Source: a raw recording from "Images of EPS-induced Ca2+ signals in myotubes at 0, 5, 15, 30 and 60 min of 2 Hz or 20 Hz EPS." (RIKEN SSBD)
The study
Differentiated mouse C2C12 myotubes (cultured skeletal muscle cells) receive low-frequency (2 Hz) or high-frequency (20 Hz) electrical pulse stimulation (EPS) for up to 60 min, as a culture model of muscle contraction. Calcium indicator fluorescence is recorded in 29 s clips.

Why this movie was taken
It is the 20 Hz clip at nominal 0 min, one of four available; the others are 2 Hz at 0, 5 and 30 min, each of a different field. Single grey panel: calcium indicator (name unknown), GFP filter setting. Brightening of a cell reports a calcium rise; differences between cells may also reflect indicator amount or thickness. 10x objective, widefield (inferred), 1.29 µm per pixel, field 867 x 660 µm. 46 frames, 0.641 s apart, 0 to 28.9 s, 50 ms exposure. The movie is thought to begin before stimulation. Switch-on was not logged; the record infers it, from the images themselves, at 10.3 to 10.9 s (frames 17-18, counting from 1), with EPS then staying on. About 13 pulses fall in each frame interval, so responses to single pulses are not resolved. Pulse voltage and width are unknown. Contrast is fixed (gamma 0.8), set per movie, without bleach correction.

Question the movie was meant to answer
Does calcium in the myotubes change with 20 Hz stimulation and, if so, when, in which cells and with what time course?

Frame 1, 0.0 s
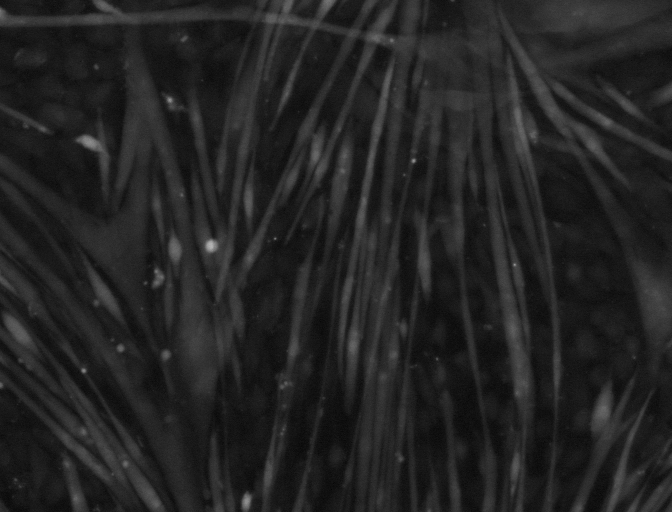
The myotubes appear to be at rest, with cytosolic calcium apparently low and their calcium stores presumably full: the indicator is dim and fairly even along each cell, and no whole myotube stands out as firing. These long cells formed by fusion of C2C12 myoblasts, and they lie in roughly aligned bundles, with some broad, branched sheets where several tubes seem to have merged. Dim rounded cells in the gaps are probably unfused, mononucleated cells, and the short, brighter spindles may be unfused or barely fused myocytes. The few very bright compact bodies are probably rounded or dying cells or debris; because indicator load and thickness also set brightness, neither they nor the spindles can be read as high in calcium from one frame.

In skeletal muscle, depolarization of the surface membrane and T-tubules moves the voltage sensor Cav1.1, which opens RyR1 and releases calcium from the sarcoplasmic reticulum; calcium binds troponin C to permit contraction, and SERCA pumps it back. C2C12 myotubes have this machinery in immature form, to varying degrees. At 20 Hz, pulses come every 50 ms, probably faster than SERCA can clear each release, so calcium should summate into a sustained rise; in C2C12 myotubes driven by light, summation already appears at 3 to 5 Hz [PMC5593883]. The experiment asks which cells respond, how fast, and whether they hold the rise.

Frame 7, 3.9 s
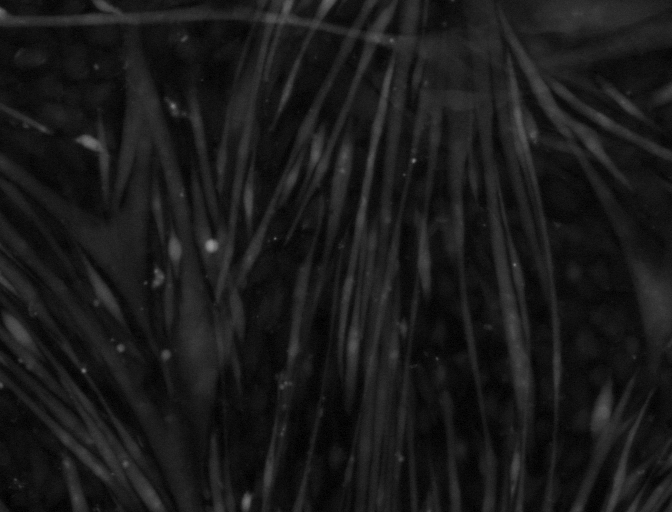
The myotubes stay at rest as whole cells: over these 3.9 s no tube brightens along its length, no calcium wave runs along one, and none shortens or twitches. Rest is not complete silence, though. A few tubes show small flares about 10–20 µm across: one at a tube's tapered end is bright at 0–0.6 s and gone by 1.3 s, another flickers inside a thick tube at about 1.9 s, and a third begins in a thin tube at 3.9 s. These are probably brief local releases from the sarcoplasmic reticulum or nuclear envelope that fail to spread, since a propagated depolarization would light the whole tube. They do not amount to a cell-wide response, so the baseline still makes a later rise easier to attribute to the pulses.

The whole field dims by about a quarter until 3.2 s, then partly recovers at 3.9 s, in myotubes, compact bodies and gaps alike. A reversible change shared by every cell is a change in illumination, not calcium being pumped out or simple bleaching; relative to unresponsive cells, resting myotube calcium holds steady to within about 2%. Most short spindles keep their extra brightness, which fits a steady difference in indicator load or thickness better than ongoing release, though a stable, higher resting calcium remains possible.

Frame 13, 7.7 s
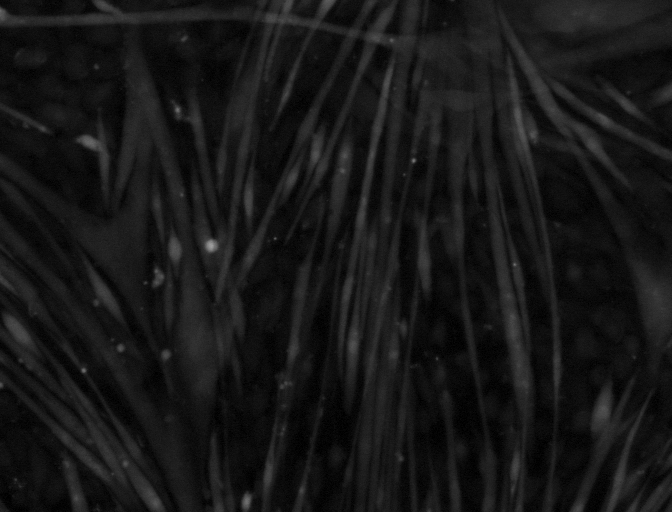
The myotubes remain at rest as whole cells: no tube, spindle or rounded cell brightens along its length and holds it, no wave travels along a tube, and none shortens. At rest, slow calcium leak from the sarcoplasmic reticulum and across the surface membrane is probably balanced by SERCA and surface pumps, so cytosolic calcium holds steady; the movie shows only the lack of net change, not these fluxes.

The small local flares continue. A thin tube lights a short stretch at 3.9–4.5 s, a spot in a broad sheet brightens by about 80% at 5.1 s and fades by 6.4 s, and the tapered tube end that was bright at the start flares again at 6.4–7.1 s. Each stays about 10–20 µm long and lasts roughly a second, so spontaneous release is present but does not recruit the rest of the cell. Their size is close to that of a myonucleus, and perinuclear release is one possibility.

The exciting light and handling have not visibly triggered cell-wide firing, which makes them less likely causes of any abrupt later rise shared by many tubes. Overall brightness wavers up and down together across the field, so it reflects illumination and not calcium. Rest alone cannot show which tubes have working Cav1.1–RyR1 coupling; an immature tube and a competent one could look equally quiet until they are depolarized.

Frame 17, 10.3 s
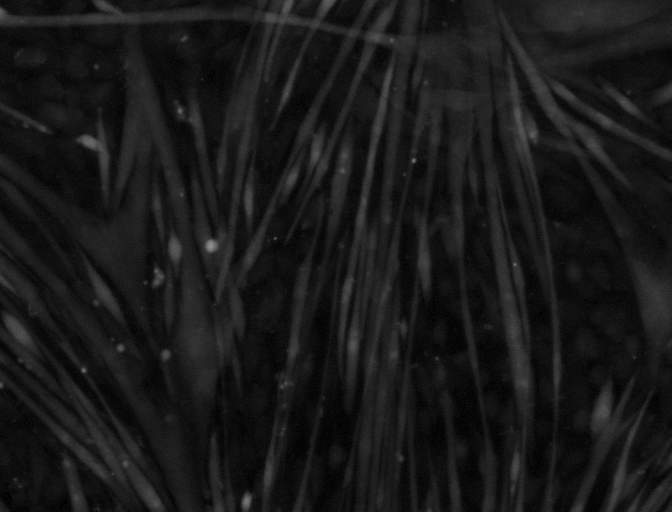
The myotubes are still at rest as whole cells at 10.3 s: through this interval no tube brightens along its length, and none shortens or pulls on its neighbours. Spontaneous activity stays local; in one tube a spot about the size of a myonucleus brightens at 8.3 s and again at 9.6–10.3 s while the rest of that tube does not change. This extends the baseline to the start of the inferred switch-on window.

In skeletal muscle, calcium release follows depolarization within milliseconds, and at 20 Hz a dozen or so pulses would fit into one frame interval. If effective pulses had been running for most of the last interval, competent tubes should probably have brightened by now. Their lack of any cell-wide response suggests that stimulation had not begun, had only just begun, or was not yet exciting the cells; since the switch-on time was itself inferred from the images, this is not independent proof of it. Each tube's present brightness is therefore its best reference for judging any later rise.

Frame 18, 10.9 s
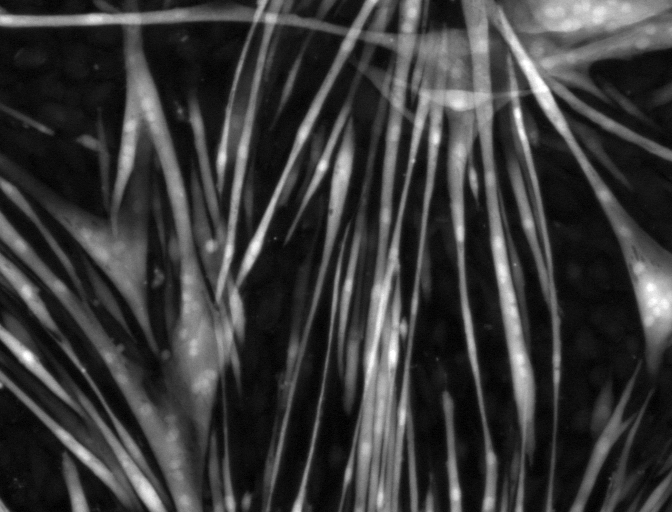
Most myotubes release calcium within one frame interval, and the pulses have almost certainly begun. Most narrow tubes and large parts of the broad branched sheets brighten severalfold, and roughly nine-tenths of the area that responds in this movie is already at least half-way up, while the gaps stay dark, so this is not an illumination change. A slow calcium wave, typically around 100 µm/s in other cells, could not fill tubes hundreds of micrometres long in 0.64 s. Depolarization opening RyR1 through Cav1.1 along each tube is the likely cause, with about 13 pulses or fewer summating; in C2C12 myotubes a spreading depolarization raises calcium throughout the cell in under 25 ms [PMC5593883]. The frames cannot resolve the rise itself or which tube led.

The recruitment is not complete. A central tube, a thin tube beside a thick one, the upper stretch of another tube and some arms of a broad sheet stay dim or rise only part-way, so they were probably not excited or coupled weakly. Many short spindles, the rounded cells and the compact bodies barely change. They probably lack mature excitation-release coupling or were not excited, and the spindles' resting brightness now looks more like indicator load. Bright ovals in rows and clusters are probably myonuclei: calcium enters through nuclear pores, although indicator often shines brighter in nuclei anyway. No gross shortening is evident, so the calcium rise does not yet demonstrate force.

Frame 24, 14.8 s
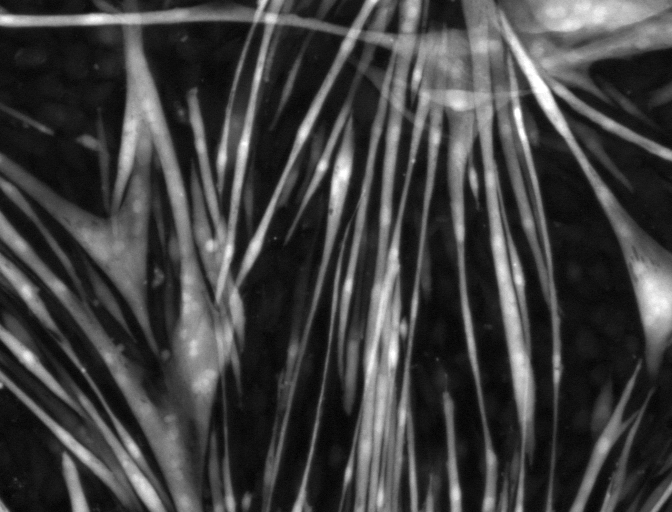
Most myotubes hold calcium high through nearly 4 s and roughly 80 pulses, staying far above rest. Release is probably balanced by SERCA uptake, with stores not yet visibly exhausted, although a saturated indicator could hide changes.

Several cells join late, and they do so along their length at once. A central tube and a thin tube beside a thick one, both dim at 10.9 s, are high by 11.6 s. Another tube is bright only along its lower stretch at 10.9 and 11.6 s, with a boundary that does not move; then the remaining 200 µm rises together to about half its final level at 12.2 s and is full at 12.8 s. The dim arms of a broad branched sheet rise part-way at first, wait, then climb along their whole length at 12.8–13.5 s. No advancing front is resolved, and any front in the first tube would have to exceed about 300 µm/s. Uncaged calcium in C2C12 myotubes spread only about 20 µm, whereas depolarization filled the cell [PMC5593883], so late electrical recruitment fits better than calcium passing along by regenerative release.

Two of these latecomers already falter. The central tube loses about 60% of its rise at 14.1 s, and the newly filled tube dips along its length at 14.8 s, while neighbours hold. Many short spindles still barely respond, and no gross shortening is evident.

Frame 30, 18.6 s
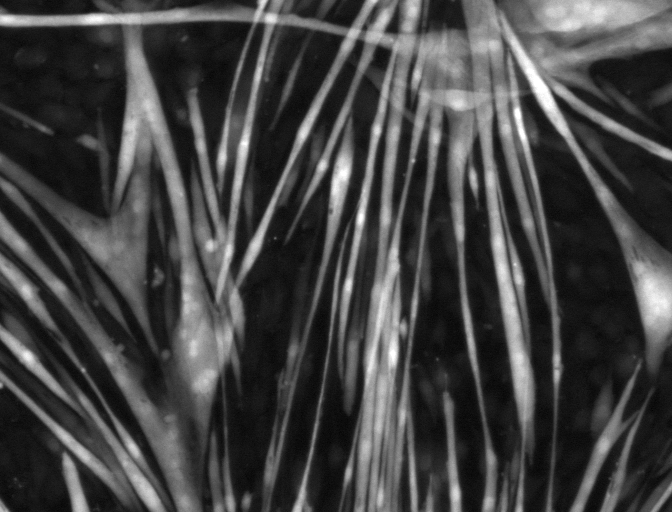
Most myotubes hold the calcium plateau through another 3.8 s of presumed stimulation, with only a slow sag to about a tenth below the early peak and no gross shortening. Release and SERCA uptake probably still nearly balance, though slight store depletion or weaker release may have begun.

Three tubes depart from this steady state. In one, calcium fills the previously dim upper end between 14.8 and 16.1 s and stays high, a further late recruitment. A second, which dipped at 14.8 s, is back by 15.4 s and holds. The third is partly recovered at 14.8 s, high at 15.4–16.1 s, low again at 16.7–17.3 s, then high by 18.0 s. It probably follows the pulses intermittently, perhaps because sodium channels inactivate and recover, or because release outruns refilling; sampling is too sparse to give its true rhythm.

Cells outside the tubes also become active. A compact body flares at 15.4 s and has largely faded by 16.7 s, so it may be a living cell with a brief transient rather than debris. A small rounded cell beside a narrow tube brightens about threefold between 16.1 and 17.3 s and stays bright, and two more rounded cells near the tip of a broad tube are beginning to rise by 18.6 s. With no sign of the immediate response seen in the tubes, these cells probably respond by a slower route than Cav1.1–RyR1 coupling.

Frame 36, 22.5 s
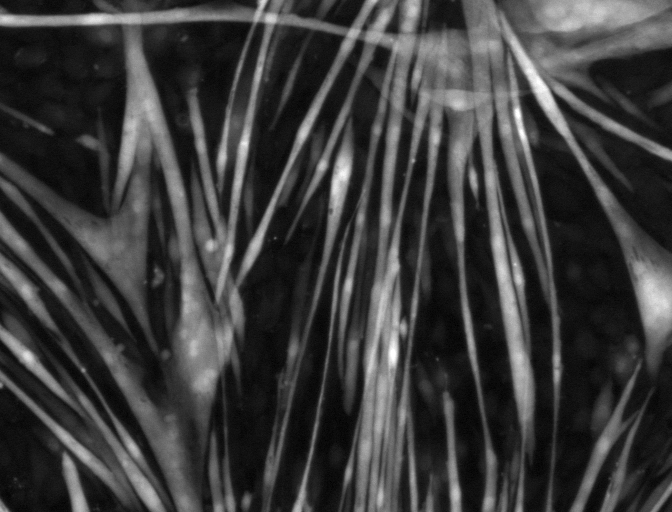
Most myotubes still hold high calcium, now for about 11.5 s and roughly 230 presumed pulses, so release and SERCA uptake remain nearly balanced. The tubes' rise has sagged by nearly a fifth from its early peak while most unresponsive spindles under the same light stay level, so shared illumination is not the cause and general bleaching explains it poorly; weaker release or early store depletion is more likely. No gross shortening appears.

One narrow tube in the central bundle, the intermittent one described earlier, stays high until 21.8 s, then loses about two-thirds of its rise along its upper part by 22.5 s while its neighbours hold. A field-wide pause in stimulation would not be so selective, so this tube has probably lost excitation or release locally, and its cytosol is being cleared by SERCA.

Two rounded, probably unfused cells beside the tip of the broad tube climb gradually from about 18.6 s to a maximum near 21–22 s and stay bright, beginning about 8 s after the tubes. Such a delayed, slow rise argues against direct Cav1.1–RyR1 coupling. Depolarized muscle cells are known to release ATP through pannexin 1, which acts on P2 receptors to raise calcium, partly through IP3 [PMC4827232]; that is one possibility here, but spontaneous activity is another.

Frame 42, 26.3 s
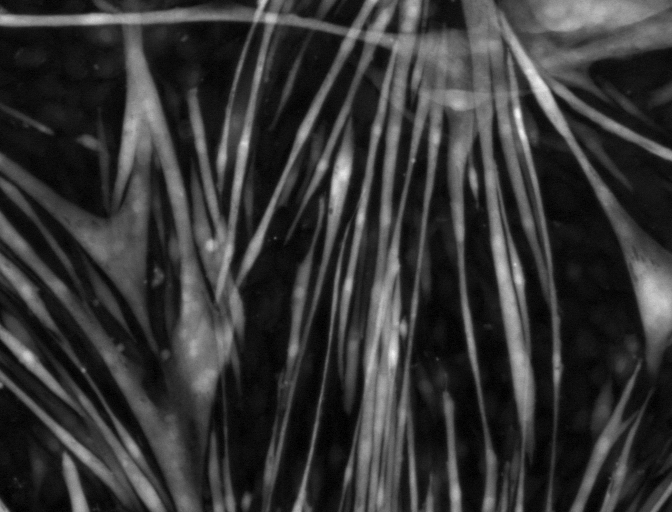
Most myotubes keep calcium well above rest, now for about 15 s and some 300 presumed pulses, with the rise about a fifth below its early peak and no gross shortening. Release therefore still nearly matches SERCA uptake.

One tube, silent along most of its length for the first 12 s of stimulation, now joins. Only its lower end, or a neighbour overlapping it there, had been bright; between 22.5 and 23.1 s some 200 µm brightens together, reaching about half its final level, and it climbs to a plateau by about 25 s. Its slim upper end rises in the same frame as its middle, so no slow wave is seen. A tube whose excitability recovers, or which only now reaches threshold for the pulses, would behave this way; the movie does not show which.

The intermittent narrow tube also recovers: its dim stretch and thin upper end refill substantially by 23.1 s, are high by about 23.8 s, and stay high through 26.3 s. Its neighbours hold throughout, so its lapse came from the tube itself, not the pulses. Such quick recovery argues against lasting damage or fully emptied stores. Reversible loss of excitability, such as sodium-channel inactivation, or brief partial store depletion fits better; calcium alone cannot separate them.

The rounded cells beside the broad tube's tip remain bright, keeping most of their rise at 26.3 s. Their signal is a slow, sustained elevation, which fits continuing release or entry, whether or not ATP triggered it.

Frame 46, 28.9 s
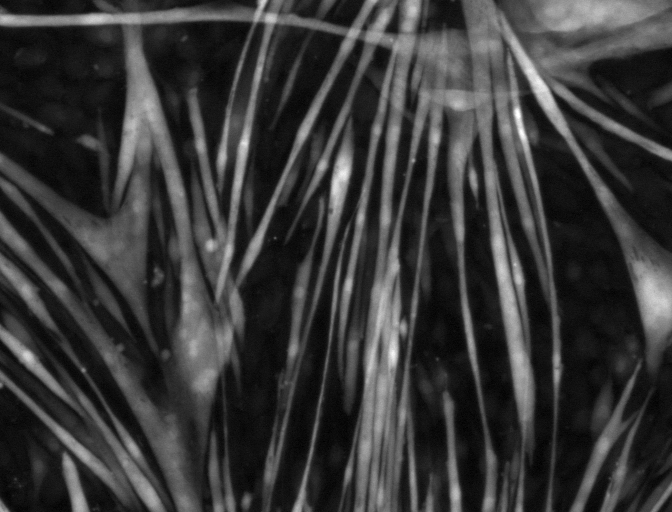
Most myotubes hold their calcium plateau to the end of the clip, about 18 s and some 360 presumed pulses after onset. The rise has slipped by a little over a fifth from its early peak, whereas most unresponsive spindles keep their brightness, so weaker release or partial store depletion is a more likely cause than general bleaching. Across most of the field, release and SERCA uptake still appear nearly balanced, though indicator saturation could mask small changes.

A few cells remain unsteady. The intermittent tube sags again at 26.9–27.6 s, partly recovers at 28.2 s and is lower at 28.9 s while its neighbour holds, so its hold on the stimulus is still weak. Another tube alternates by nearly a tenth between successive frames, probably a faster, pulse-related rhythm sampled too slowly, which suggests that its release is not completely fused. The rounded cells beside the broad tube's tip fade slowly but keep about 70% of their rise.

The myotubes still do not grossly shorten. Firm attachment could make contraction nearly isometric, or their sarcomeres may be too immature to pull strongly; calcium cannot distinguish these.

Taken together, 20 Hz stimulation probably drives a fast, sustained rise in most tubes, with late recruitment in some, intermittent failure in at least one, and little response in many spindles. The pulses never visibly stop, so recovery to rest and longer-term fatigue remain untested.

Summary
Myotubes convert depolarization into calcium release: Cav1.1 opens RyR1 on the sarcoplasmic reticulum, and SERCA pumps the calcium back. That pathway is known from other work; this movie shows only the indicator. From 0 to 10.3 s no tube responded as a whole, although a few showed local flares 10–20 µm across lasting about a second; shared brightness changes were illumination. By 10.9 s most had brightened severalfold while the gaps stayed dark, as expected if 20 Hz pulses release calcium faster than it is cleared. Some tubes or parts of tubes joined later, at 11.6–13.5 s, 14.8–16.1 s and, in one case, 22.5–25 s. Most then held a plateau to 28.9 s that sagged by a little over a fifth while most unresponsive spindles stayed level, so release and uptake were nearly balanced with slowly weakening release, although indicator saturation could hide changes. One narrow tube was intermittent, dropping at 14.1, 16.7–17.3 and 22.5 s and sagging again near the end. Many spindles barely responded, and a few rounded cells brightened only from about 16–19 s and stayed bright. No gross shortening appeared, so force remains unknown.

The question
Calcium does rise, in most myotubes, and the movie shows this clearly. The frames at 10.3 and 10.9 s bracket the onset, while those at 14.8, 22.5 and 28.9 s show the sustained plateau. Narrow tubes and broad sheets respond; many short spindles and most rounded cells do not. The answer is partial for cause and time course. Switch-on was inferred from this same rise, so latency cannot be measured and there is no unstimulated control. The 0.64 s sampling hides the rising phase and single-pulse responses, uncalibrated brightness gives no concentration, and the pulses apparently never stop, leaving recovery untested. The 2 Hz clip at 0 min swings up and down between frames instead of holding steady, which fits summation at 20 Hz, but one field each cannot establish frequency dependence.

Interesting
1. Some tubes join seconds late, one about 12 s late, and then some 200 µm rises together, with no slow front. Uncaged calcium spreads only about 20 µm in C2C12 myotubes while depolarization fills the cell [PMC5593883], so late electrical recruitment is likelier than a calcium wave. The delay is clear, the mechanism uncertain. Test with voltage imaging and fast line scans while varying pulse strength, and stain for Cav1.1 and RyR1.

2. One narrow tube lapses and recovers repeatedly while its neighbours stay high. I am confident the failure is local; sodium-channel inactivation or brief store depletion could explain it. Record voltage and store calcium together, and vary pulse strength and frequency.

3. Two rounded cells beside a broad tube's tip begin to brighten at about 18.6 s, peak near 21–22 s and still keep about 70% of their rise at the end; another rounded cell rises at 16–17 s. ATP from stimulated tubes could signal to them [PMC4827232], but with so few cells this is speculative; spontaneous activity is equally possible. Compare unstimulated fields, then add apyrase or P2Y blockers, and identify the cells by staining.

